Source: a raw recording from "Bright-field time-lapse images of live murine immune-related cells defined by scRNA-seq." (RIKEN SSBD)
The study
Single live mouse cells were filmed in bright field, then isolated by an automated cell picker and profiled by single-cell RNA sequencing, which gave each cell its type. One set covers three cell lines (T cell, leukemia, hematopoietic progenitor), the other primary blood mononuclear cells (CD4+ T, CD8+ T and B cells).

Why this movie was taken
It is one of many recordings made to pair a cell's label-free appearance over time with its sequencing-defined type; it was not chosen for any event. This cell was assigned to the hematopoietic progenitor line; the lines were apparently imaged as a mixture (inferred from the file name). Single greyscale panel, transmitted light, one focal plane, Nikon Ti2-E, 20x objective. There is no fluorescent marker; brightness is optical contrast and depends on focus. 30 frames, 1 min apart, 0 to 29 min. The 32 x 32 µm crop was enlarged 4x (bicubic) to 0.08 µm per pixel, with fixed contrast and no frames dropped or averaged, so fine detail is limited. The crop appears re-centred on the cell in each frame (inferred), so travel across the dish cannot be read. No treatment or control is recorded; medium, temperature and substrate are unknown.

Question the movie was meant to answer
What do the outline, size and internal texture of this cell look like over 29 min, and do they change?

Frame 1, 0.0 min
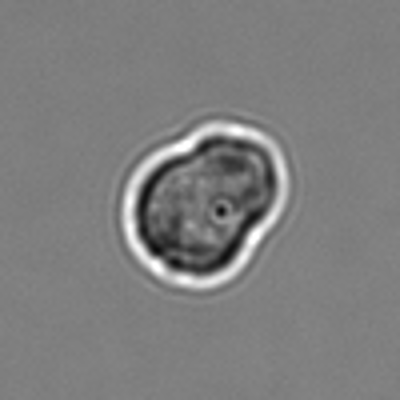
The cell is a mouse hematopoietic progenitor, a line identity assigned by sequencing after filming. Cells of this kind generally grow loosely attached or in suspension, with a large nucleus in relatively little cytoplasm. A contractile actin-myosin cortex under the membrane sets their shape: where it tightens the surface draws in, and where it weakens or actin pushes outward the surface bulges. No treatment is recorded, so the movie asks how much this cell remodels itself unprompted over half an hour, with refractive differences as the only contrast.

At the start the cell is not a resting sphere. It is roughly 12.5 µm long, with a broad body and a smaller lobe joined through shallow indentations on opposite sides. This probably reflects an uneven cortex, as in a polarised or protruding cell. An unequal late division or two closely apposed cells would look similar, but no boundary crosses the wide neck, so a single cell is the simpler reading. The continuous, sharp margin suggests an intact membrane. The mottled interior fits organelles and nucleus overlapping in projection, and I cannot outline the nucleus. The compact, ringed dark spot near one indentation is probably a refractile granule, lipid droplet or vesicle; its ring may be partly diffraction. Whether the waist deepens, relaxes or moves should separate these possibilities.

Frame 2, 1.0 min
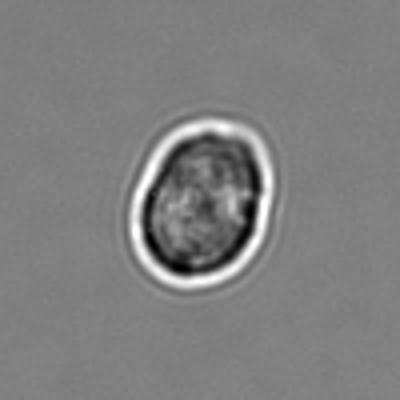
The progenitor softens its waist within a minute but stays elongated: both indentations become much shallower, while the long axis remains about 12 µm and the ratio of length to width hardly changes. Partial relaxation of local cortical tension at the waist, with cytoplasm spreading back between the lobes, would do this: actin-myosin cortices can reorganise within tens of seconds. The shallower waist argues against a cleavage furrow, which would normally keep tightening, and makes two apposed cells less likely.

The long axis has also swung round by about 25°, and the two remaining dips lie close to where that turn would carry the earlier ones. The cell may therefore have turned as a whole, keeping its waist, or the contracted zones may have shifted around the cortex. The outline covers slightly less area, but this is a projection, so the cell may have grown taller rather than lost volume.

The interior has rearranged too: the ringed granule is no longer recognisable, so it probably moved or left focus, and a dark patch beside one remaining notch cannot be matched to it. The margin stays continuous, with no sign of rupture.

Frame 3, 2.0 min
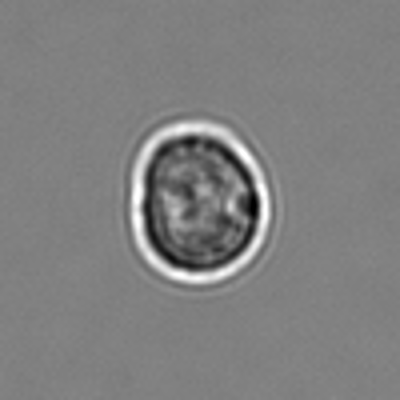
The progenitor shortens to about 11 µm and rounds up further, while its long axis swings another 30° in the same direction. Its two indentations have become very shallow but are still recognisable: one is a faint dip, the other an oblique, nearly straight side, each roughly where the turn would carry the previous dip. The outline therefore fits a relaxing waist carried round with a turning cell, or contracted zones moving around the cortex, better than one shoulder flattening as an unrelated notch fills out. Cortical tension has probably become more even, letting cytoplasm fill the neck. A waist that is almost gone further weakens the case for a division furrow.

A dark patch lies against the margin at a blunt corner beside the oblique side, now with a rounded inner edge and a bright spot beside it. It has not moved with the turn of the outline, so I cannot tell whether it is the patch of a minute ago. A peripheral vesicle or granule, a membrane fold or a shifting surface slope would all fit. The central mottling has rearranged, as organelle movement, cell rotation or a focus shift could each cause.

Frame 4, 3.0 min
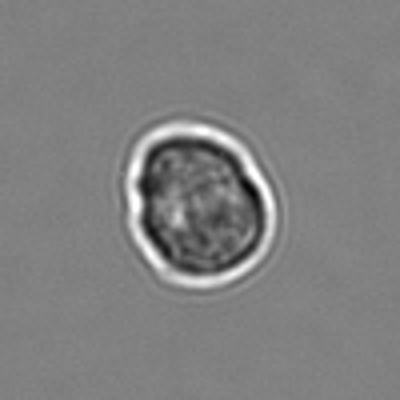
The progenitor stops rounding and regains its waist. The faint dip on one flank sharpens into a small notch, while the oblique side opposite becomes slightly concave, giving two broad, unequal lobes; the long axis lengthens slightly, to about 12 µm. Uneven actin-myosin tension probably drew in the cortex again at these sites while cytoplasm pushed the neighbouring surface outward.

The outline has also turned about 15° further in the same direction, some 70° since the start, and the notches lie near where that turn would carry the flattened waist. The waist therefore probably never disappeared completely; it shallowed and deepened again as the cell, or its pattern of cortical contraction, moved round. Contraction waves that travel around single cells are known in mouse embryo blastomeres (PMC8982894). A waist that persists is weaker evidence against a furrow than one that vanishes; still, no boundary crosses the wide neck.

The compact peripheral patch and its bright neighbour are gone; a dark crescent now borders the concave side, and a diffuse dark area lies inside the opposite notch. This pairing with indentations makes folded or steeply curved surface plausible. The margin remains continuous.

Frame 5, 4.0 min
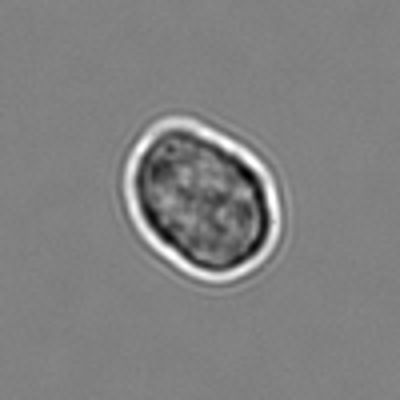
The progenitor loses its notch within a minute and becomes a smoother, slightly narrower oval about 12 µm long, its long axis turning a little further in the same direction as before. The notched flank fills out into a gentle curve, while the concave side opposite is nearly straight. A shallow flattening appears further along the formerly notched flank, beyond where the small turn would carry the notch. Cortical tension probably relaxed at the notch and drew in the neighbouring cortex, with cytoplasm shifting toward the relaxed surface. A slight roll could produce much of this. A shallow waist that keeps changing, rather than steadily tightening, again fits a restless cortex better than a furrow.

A diffuse dark area again lies on this side of the cell, now separated from the margin by paler cytoplasm. It is not where the turn of the outline would carry the area of a minute ago, so it need not be the same structure; an organelle cluster, or a fold above or below focus, would fit. A small dark spot nearby looks like a ringed granule, resembling the one at the start, but I cannot establish that they are the same.

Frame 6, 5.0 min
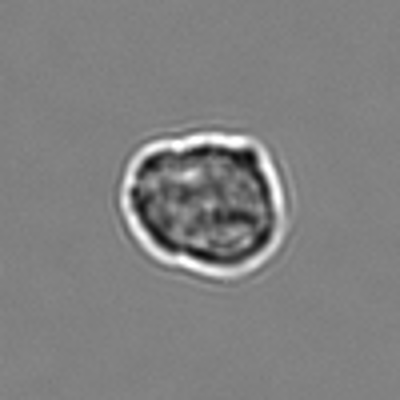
The progenitor changes from a smooth oval into a more angular body with several small irregularities, while its length stays near 12 µm and its long axis turns a further 30-35°. One flank is gently scalloped and ends in a blunt, dark-edged corner; the opposite flank has a small notch. Patchy actin-myosin contraction probably draws in parts of the cortex, leaving folds or short actin-driven ruffles where the surface is slack.

The main dips again lie on opposite flanks, near where the turn would carry the flattened sides of a minute ago. Since the start the outline has turned roughly 115° in one direction, in steps of about 15-30° a minute. The cell probably turns steadily with an uneven shape, or its contracted zones travel around the cortex; without a visible substrate or path I cannot say what drives it. The scattered, variable dents fit a division furrow poorly.

A curved dark bar now lies inside one end, with fine arcs between it and the margin. This may be a surface fold seen through the cell or an organelle boundary; I cannot tell which. The ringed granule and dark cluster are no longer identifiable. The margin remains closed, without the large, smooth blebs typical of dying cells.

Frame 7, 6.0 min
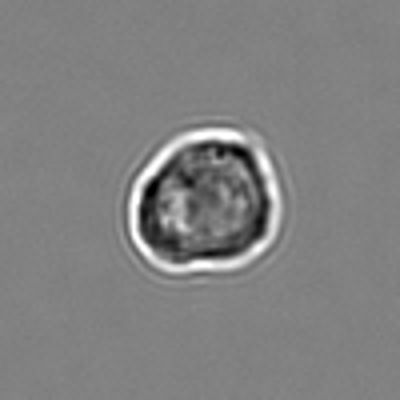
The progenitor pulls in and smooths its surface, becoming about 11 µm long and as compact in projection as at 2 min. The scalloped flank has become one smooth slope and the sharp corner has blunted, while the side opposite keeps only a shallow, broad dip. The long axis swings on in the same direction. Small slack folds or ruffles were probably taken up as cortical tension evened out. A roll could also have hidden them, and the smaller projected area does not show a loss of volume.

At the blunted corner, the bright edge fades over a short stretch with a faint grey patch just outside. This could be a thin membrane ruffle or a small bleb out of focus; the dark inner border continues past it, so I see no evidence of rupture.

The curved bar is gone, making a transient or rotated fold more plausible than a stable organelle boundary. A rounded, more even central region with arcs along one side may be the nucleus, but its border is incomplete. A small, bright-edged granule lies near the margin, its identity with earlier ones unproven.

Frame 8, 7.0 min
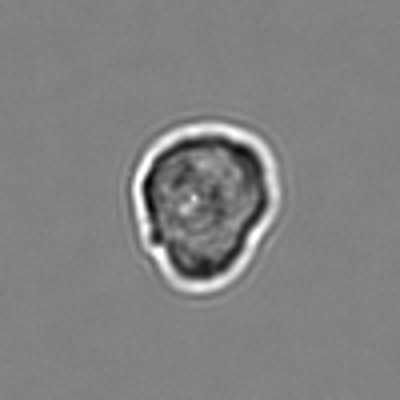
The progenitor reverses its compaction and shows a tapered lobe on a broad, domed body, lengthening to about 11.5-12 µm. A sharp step indents one flank where the lobe begins, and a gentler concavity lies opposite. Cortical contraction around this base probably pushes cytoplasm into the lobe, or the body narrows behind a region of weaker cortex. Hematopoietic cells can polarise this way, but without a readable path I cannot call the lobe a front or a rear.

The long axis has now swung about 215° in one direction since the start, and the lobe lies close to where that turn would have carried the original smaller lobe. It may be the same lobe, shallower at times but carried round with its waist, rather than a new one; a roll bringing a hidden lobe into profile is also possible. The neck remains wide with no boundary across it, so a deeper waist does not show division.

The small dark knob at the step is probably a tight membrane fold or short ruffle. At the previous corner, the grey patch has gone and the edge is continuous, fitting a transient ruffle or bleb, or a focus effect. The rounded central region is no longer distinct, weakening my nuclear reading. Two bright central spots may be granules, but I cannot link them to earlier ones.

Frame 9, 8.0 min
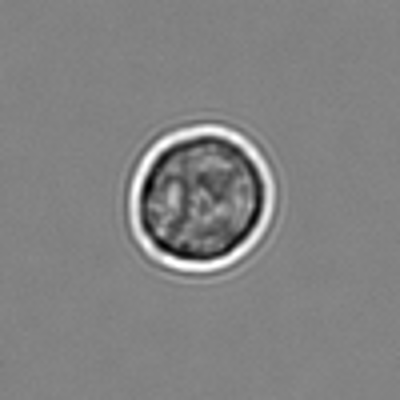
The progenitor retracts its lobe and rounds up, going from its most lopsided recent shape to a nearly circular profile about 10 µm across within a minute. Actin-myosin tension probably evened out around the cortex, pulling the lobe's cytoplasm back into the body. The step and the opposite concavity are both gone, which a committed division furrow would not do. Alternatively, the lobe now points along the line of sight, so a circular profile does not prove a sphere. The smaller projected area again need not mean lost volume.

The dark knob at the step has vanished with the indentation, fitting a temporary fold or ruffle smoothed out as the surface tightened. The margin is continuous, with no bleb.

The interior now shows an elongated pale patch bordered by a dark arch toward one flank. This could be a vacuole, a nuclear fold or the retracted lobe seen through the cell. The two bright central spots are no longer identifiable.

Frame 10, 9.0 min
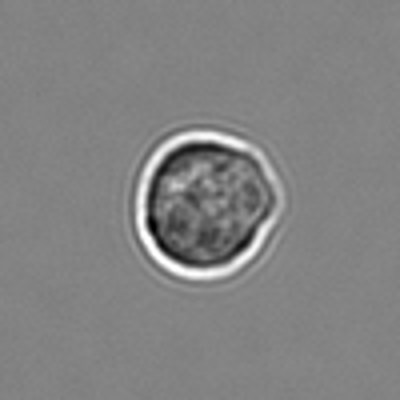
The progenitor breaks its round profile by pushing out one short, blunt-tipped protrusion, while the rest of the cell stays rounded. The change is local: the cell lengthens only slightly, to about 10.5 µm along that axis, with a shallow dip at one base of the protrusion and a nearly straight shoulder on the other side. The cortex probably weakened there and let cytoplasm bulge out, or actin assembly pushed the membrane forward. A roll could instead have brought the hidden lobe partly back into profile, but this is smaller and more pointed than the lobe at 7 min.

The margin is fainter around the tip, as expected where the cell edge is thin, though a tip out of focus would look similar. Just inside, a pale arc continues the curve of the main body, suggesting thin cytoplasm capping the body, or a fold beneath it. The edge remains closed.

The elongated pale patch and dark arch are gone, weakening my vacuole reading; the interior is now finely mottled, with no nuclear outline.

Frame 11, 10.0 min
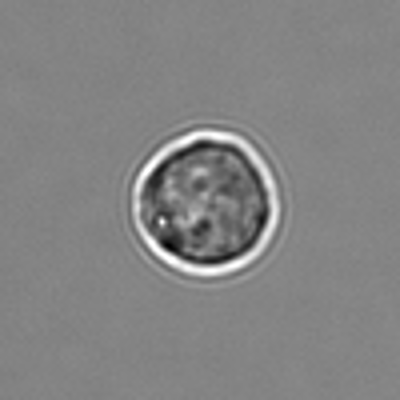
The progenitor takes back its short protrusion within a minute. The flank that carried it is now smoothly convex, so that bulge was transient, as a locally weakened cortex regaining tension would produce. The cell stays about 10-10.5 µm across, but tension is still uneven: a low corner and two flatter sides remain. Roughly opposite the lost protrusion, the margin is thinner and fainter, with a pale strip of cytoplasm between two dark peripheral patches. This is probably a new shallow bulge with folded or steep membrane at its ends. A roll could instead have carried the old protrusion there, since the interior has also rearranged.

A compact, very bright granule with a dark rim now lies at the inner side of this pale strip. It is probably a lipid droplet or vesicle coming into focus rather than newly made, and I cannot link it to earlier granules. The margin stays closed, and no nuclear outline is clear.

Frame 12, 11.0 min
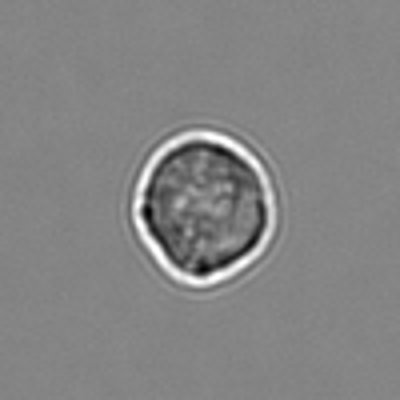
The progenitor pushes out again at a new site, drawing one end into a blunt taper while the far end rounds into a smooth dome. It lengthens to about 11 µm with its width nearly unchanged. One side of the taper is straight to slightly concave and the other is flattened, so cortical tension probably tightened along these flanks and pushed cytoplasm toward a weaker end. The low corner seen a minute ago is gone. A roll could instead have swung that corner, or a hidden lobe, to this position.

The pale peripheral strip and its two dark patches have disappeared, fitting a short-lived bulge or rotation. Compact dark spots now sit at the tip and at the shoulder where the straight flank begins, probably tight membrane folds where the surface bends sharply.

The bright granule is no longer visible, probably because it moved or left focus. Paler, smoother cytoplasm borders the mottled centre along one side; this might mark a nuclear edge, but it is incomplete. The margin stays closed.

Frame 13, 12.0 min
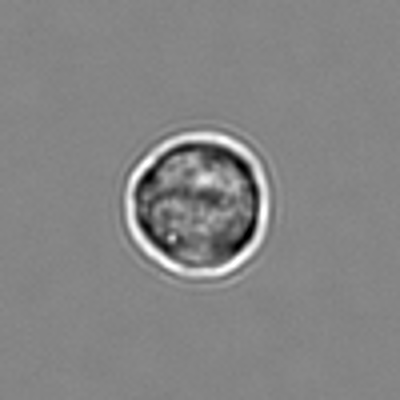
The progenitor draws its tapered end back within a minute and returns to a nearly round profile about 10-10.5 µm across. The former tip is now blunt and slightly flattened, and its dark spot is gone, as a tight membrane fold would be once the sharp bend relaxed. Tension probably evened out, returning cytoplasm to the body, although the taper could have turned toward the line of sight.

The cortex is not uniform: a low, blunt bulge rises on the flank that carried the shoulder, with dark patches at both ends and a faint dip at one of them. This repeats the pattern of the shallow bulge at 10 min.

An arched dark band now crosses the middle, recalling the arch seen when the cell rounded at 8 min. Without matching indentations at its ends, it is more probably a nuclear or surface fold than a division boundary. A compact bright granule with a dark neighbour has appeared near one flank; like the stronger internal contrast, this could reflect rotation or focus.

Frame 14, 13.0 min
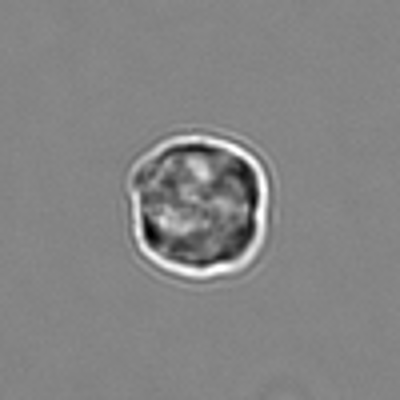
The progenitor goes from a nearly smooth, round profile to an angular one, with surface activity again split among several small sites while its overall size stays near 10 µm. The low bulge seen a minute ago has largely flattened, leaving a short, blunt protrusion at one end with a sharp step at its base. Cortical tension probably tightened along that flank while cytoplasm pushed out where the cortex was weaker, or actin assembly drove the tip forward. The protrusion's faint margin and missing dark inner border fit a thin edge, as at 9 min, though a tip out of focus would look similar.

A small notch indents the flank opposite, and a shallow dip lies on a third side. These scattered dents again look like patchy contraction, although a roll could have exposed them.

The arched band is gone, supporting a transient or rotated fold over a division boundary. The compact granule is no longer visible, probably moved or out of focus. I see no clear rupture.

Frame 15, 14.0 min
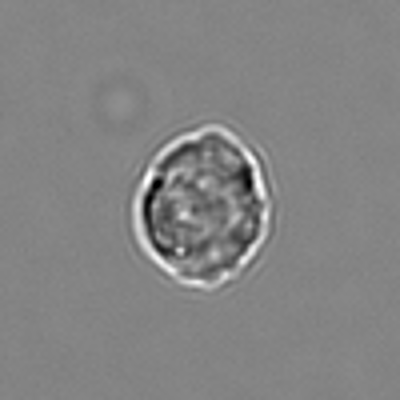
The progenitor elongates, reversing its compact phase: it lengthens from about 10.5 to 12 µm while its width stays near 10 µm. One end becomes a broad, tapered cap with a blunt tip, and the far end narrows to a smaller corner beside a shallow notch. Cortical tension around the flanks probably pushes cytoplasm toward weaker cortex at the ends, mainly into the cap. Two dark patches lie against opposite flanks near its base, repeating the pattern beside earlier bulges, so steep or folded membrane may mark where the cap meets the body. No boundary or deep waist joins them, so this does not indicate division.

The earlier short protrusion and the sharp step at its base are gone; that flank is now rounded with a dark inner border. A roll could explain part of this, and the larger projected area need not mean growth.

One flank's margin is thin and locally faint beside a small dip, possibly a ruffle, with no visible spill of contents. A sharp, bright granule appears near the opposite flank, and the interior looks finer-grained, though a focus change could also do this.

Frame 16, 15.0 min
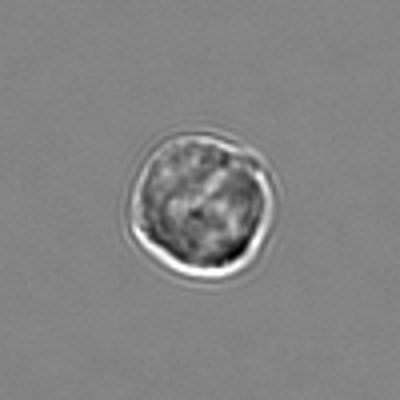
The progenitor takes back both tapered ends within a minute and rounds up again, its long axis shortening from about 12 to 10.5 µm. As in earlier rounding episodes, cortical tension probably evened out and returned cytoplasm to the body, though a tapered end turned toward the line of sight would look similar. The paired dark patches at the cap's base went with the taper, which supports reading them as steep or folded surface rather than stable organelles.

A low, thin-edged blister rises on one shoulder, with the brighter body margin interrupted beneath it and small dark spots inside. This is probably a small bleb or ruffle over locally weakened cortex; its outer edge looks closed. The flank across the cell is flattened and ends in a blunt corner.

The margin is thick with a dark inner border on the flattened side but thin and faint opposite, so the cell probably slopes unevenly or is tilted in focus. A pale streak now runs inward from near the blister, possibly a fold or nuclear cleft, and the bright granule is no longer visible.

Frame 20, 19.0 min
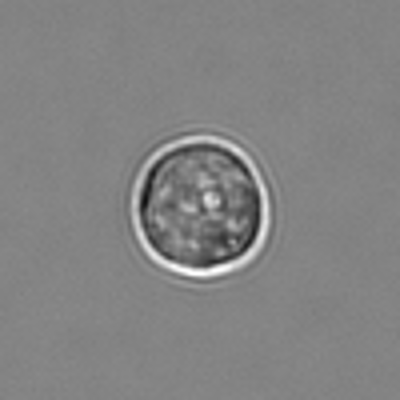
The progenitor settles into its longest rounded phase so far. The shoulder blister and flattened flank are gone within the first minute. Apart from a slight oval stretch around 17 min, the cell then stays nearly circular, about 10-10.5 µm across, with only a low, blunt corner left. Actin-myosin tension has probably evened out around the cortex, leaving no weak site large enough for a lobe. The smooth, continuous margin supports my reading of the blister as a transient bleb or ruffle. The edge is dimmer than in the first 13 min, so the cell probably sits differently relative to the focal plane, which could hide small surface relief.

Peripheral dark patches and the mottling keep rearranging, and no consistent turn matches the interior from one minute to the next, so organelles are moving or the cell is rolling out of plane. Four minutes without a lobe favour real retraction only modestly, since a lobe pointing along the line of sight is not excluded. A bright granule lies near the centre at 18 and 19 min, perhaps the same one.

Mitotic rounding could look similar, but I see no chromosome plate or furrow; a quiet spell between shape changes is as likely.

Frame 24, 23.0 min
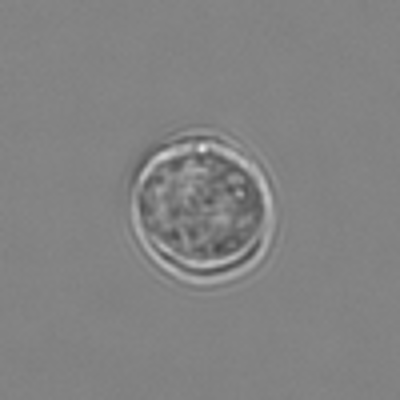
The progenitor stays nearly circular and sends out no lobe, but its edge separates into two contours. At 20 min the margin fades over about half the circumference, and at 21 min a faint arc lies outside one flank, when it could still be diffraction. By 22 min a smooth second contour is clear there, about 1.2 µm outside the inner one, and a dark crescent separates them at 23 min; a fainter pair appears at the opposite end.

The cell has most probably tilted or changed height relative to the focal plane. Edge contrast falls to about half that of the rounded phase just as the contours separate, and at both ends the inner contour lies inside, and the outer one outside, the earlier edge. Another untreated cell of this line shows similar doubled edges where its rim is dim. A broad, shallow bleb, with plasma membrane lifted from the cortex by clear fluid, remains possible, but the contour develops over about 2 min, whereas bleb expansion usually stops within 10-30 s (PMC4632591).

The interior also becomes finer-grained and lower in contrast, and dark spots seen at 20 and 22 min are gone. The same change in focus would do this, so it is not evidence of swelling, injury or failing contractility. The outer margin stays closed, with no visible rupture.

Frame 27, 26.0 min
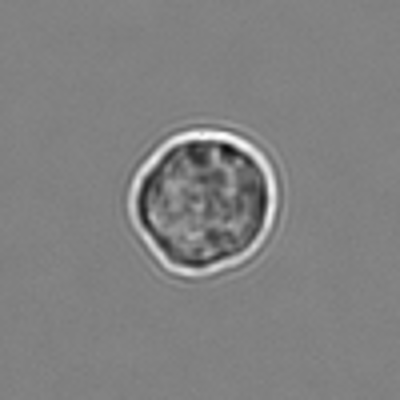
The progenitor returns to active reshaping as its double contour closes. The crescent is already narrower and partly filled at 24 min, leaving a thin inner line, and by 25 min one continuous margin surrounds the cell. The rim thickens and brightens again from 24 to 26 min, so a tilted cell settling, or a return of focus, probably merged the two edges. Bleb retraction, in which a new cortex forms under the lifted membrane and pulls it back over 1-2 min (PMC4632591), would close it on a similar schedule and is not excluded. Either way, the margin shows no rupture.

The outline becomes angular at 24 min, and its corners change each minute, ending with a blunt corner flanked by a straight side and a shallow dip. Patchy cortical tension has probably returned, with overall size little changed.

Internal contrast recovers at 25 min, probably in large part through focus. An irregular dark central patch at 25 min is gone a minute later, fitting a fold or passing organelles better than a chromosome plate.

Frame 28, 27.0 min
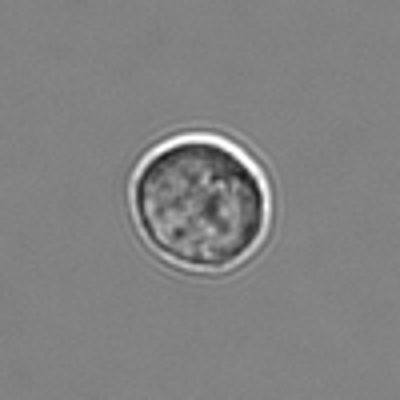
The progenitor smooths out again, its blunt corner and neighbouring dip relaxing within a minute into a compact, nearly round profile that is slightly smaller in projection. The straight side beside that corner has filled out into a convex curve, so cortical tension probably evened out there and cytoplasm moved in behind the membrane. Some unevenness remains: a low corner persists at the end nearest the lost dip, and a flank across the cell is now flattened, with a dark patch beneath it. A small roll could have shifted an existing corner and flat side to these places.

The margin is closed, with no return of the wide crescent.

The paired dark patches and the pale strip between them are gone, while a compact dark spot and an elongated off-centre dark patch appear. These are probably organelles or folds brought into view by movement, rotation or focus; no furrow or nuclear outline is visible.

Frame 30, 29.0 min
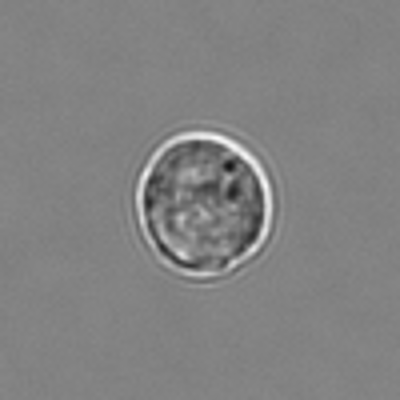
The progenitor goes through one more quick shape cycle and ends the movie intact and compact. At 28 min one flank pulls into a shallow concavity beside a blunt, thin-edged corner; by 29 min both are gone and the cell is a smooth, slight oval, about 10.5 µm long. Cortical tension probably tightened along that flank, then evened out, although rolling could contribute. A small notch with a dark inner spot now marks the base of a low, pale bulge at one end, probably a new local bulge over weaker cortex.

Two compact dark spots appear near one flank. They are probably granules or vesicles moved or turned into focus, and I cannot link them to earlier ones.

Over 29 min the cell went from a two-lobed form about 12.5 µm long, whose waist moved steadily round it for the first minutes, to a rounder one with smaller, quickly reversed bulges. There was no division and no visible rupture. Reshaping to the end fits a cortex that is still contractile, while the projected outline cannot establish a volume change.

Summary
A hematopoietic progenitor's shape depends on balance between actin-myosin cortical tension, internal pressure and membrane-cortex attachment. Patchy tension can squeeze cytoplasm into lobes, and evening tension restores a rounder body. This probably explains the movie, although neither actin nor myosin is labelled.

The cell began two-lobed, about 12.5 µm long. Over the first 5 min its waist shallowed, deepened and became dented, while the outline turned steadily in one direction, about 115° in all. The turn appeared to continue to 7 min, when a tapered lobe stood near where the original lobe would have been carried. By 8 min the cell had rounded up. Smaller tapers and protrusions followed at 9, 11, 13 and 14 min, most withdrawn within a minute, and a shoulder blister at 15 min was gone by 16 min. The cell then stayed mostly round. A double contour was clear at 22-23 min and gone by 25 min; it came with the faintest edge contrast of the movie, so tilt or focus is more likely than a bleb. Smaller reshaping continued until the cell ended as a slight oval, about 10.5 µm long, at 29 min. There was no division or visible rupture. Rolling may have contributed to the apparent changes.

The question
The movie answers partly. Outline clearly changes: two-lobed at 0 min, angular at 5, nearly round with a low corner at 10, blistered at 15 and a smooth oval at 29. Projected length is still about 12 µm at 5 min, falls to about 10.5 µm by 8 min, and rebounds clearly only at 14 min, to nearly 12 µm. Projected area falls from about 90 to 77 µm² by 8 min and then stays near that. This does not establish volume loss, because height is unseen. Internal texture stays mottled, but its granules, patches and bands rearrange so much that frames a minute apart generally match no better than unrelated ones. Organelle movement, rotation and focus cannot be separated, and the nucleus is never reliably outlined. One cell also cannot show what is typical of the line.

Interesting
1. The waist moves round the cell at about 15-30° a minute for the first 5 min. The whole cell may be turning, or zones of contraction may travel around the cortex, as in mouse blastomeres (PMC8982894). Confidence in the turn is moderate to high, in its cause low, because the interior does not consistently follow it. A membrane and nuclear label with faster frames could decide.

2. Large lobes are rare after 8 min, with one return at 14 min. The cell may be losing polarity or attachment, or fluctuating normally: another cell of this line kept a lobe for about 16 min, rounded up and then became lobed or tapered again. Confidence that the change is real is moderate, its cause low. Longer recordings of many cells, with an actin or myosin reporter and mild myosin inhibition, could test this.

3. The double contour at 22-23 min closes by 25 min. Cell edges at different heights, with the cell tilted or shifted in focus, explain it best; a reversible bleb is possible. Confidence in a bleb is low. Membrane and actin labels with fast z-stacks would distinguish these.

4. Dark patches flank the bases of bulges at 10, 12 and 14 min. They may be folded membrane at the junction of tense and weak cortex, organelles, or refraction from steep surface. Confidence in the recurring pattern is moderate, in folding low. Three-dimensional membrane imaging, paired with an organelle marker, could decide.

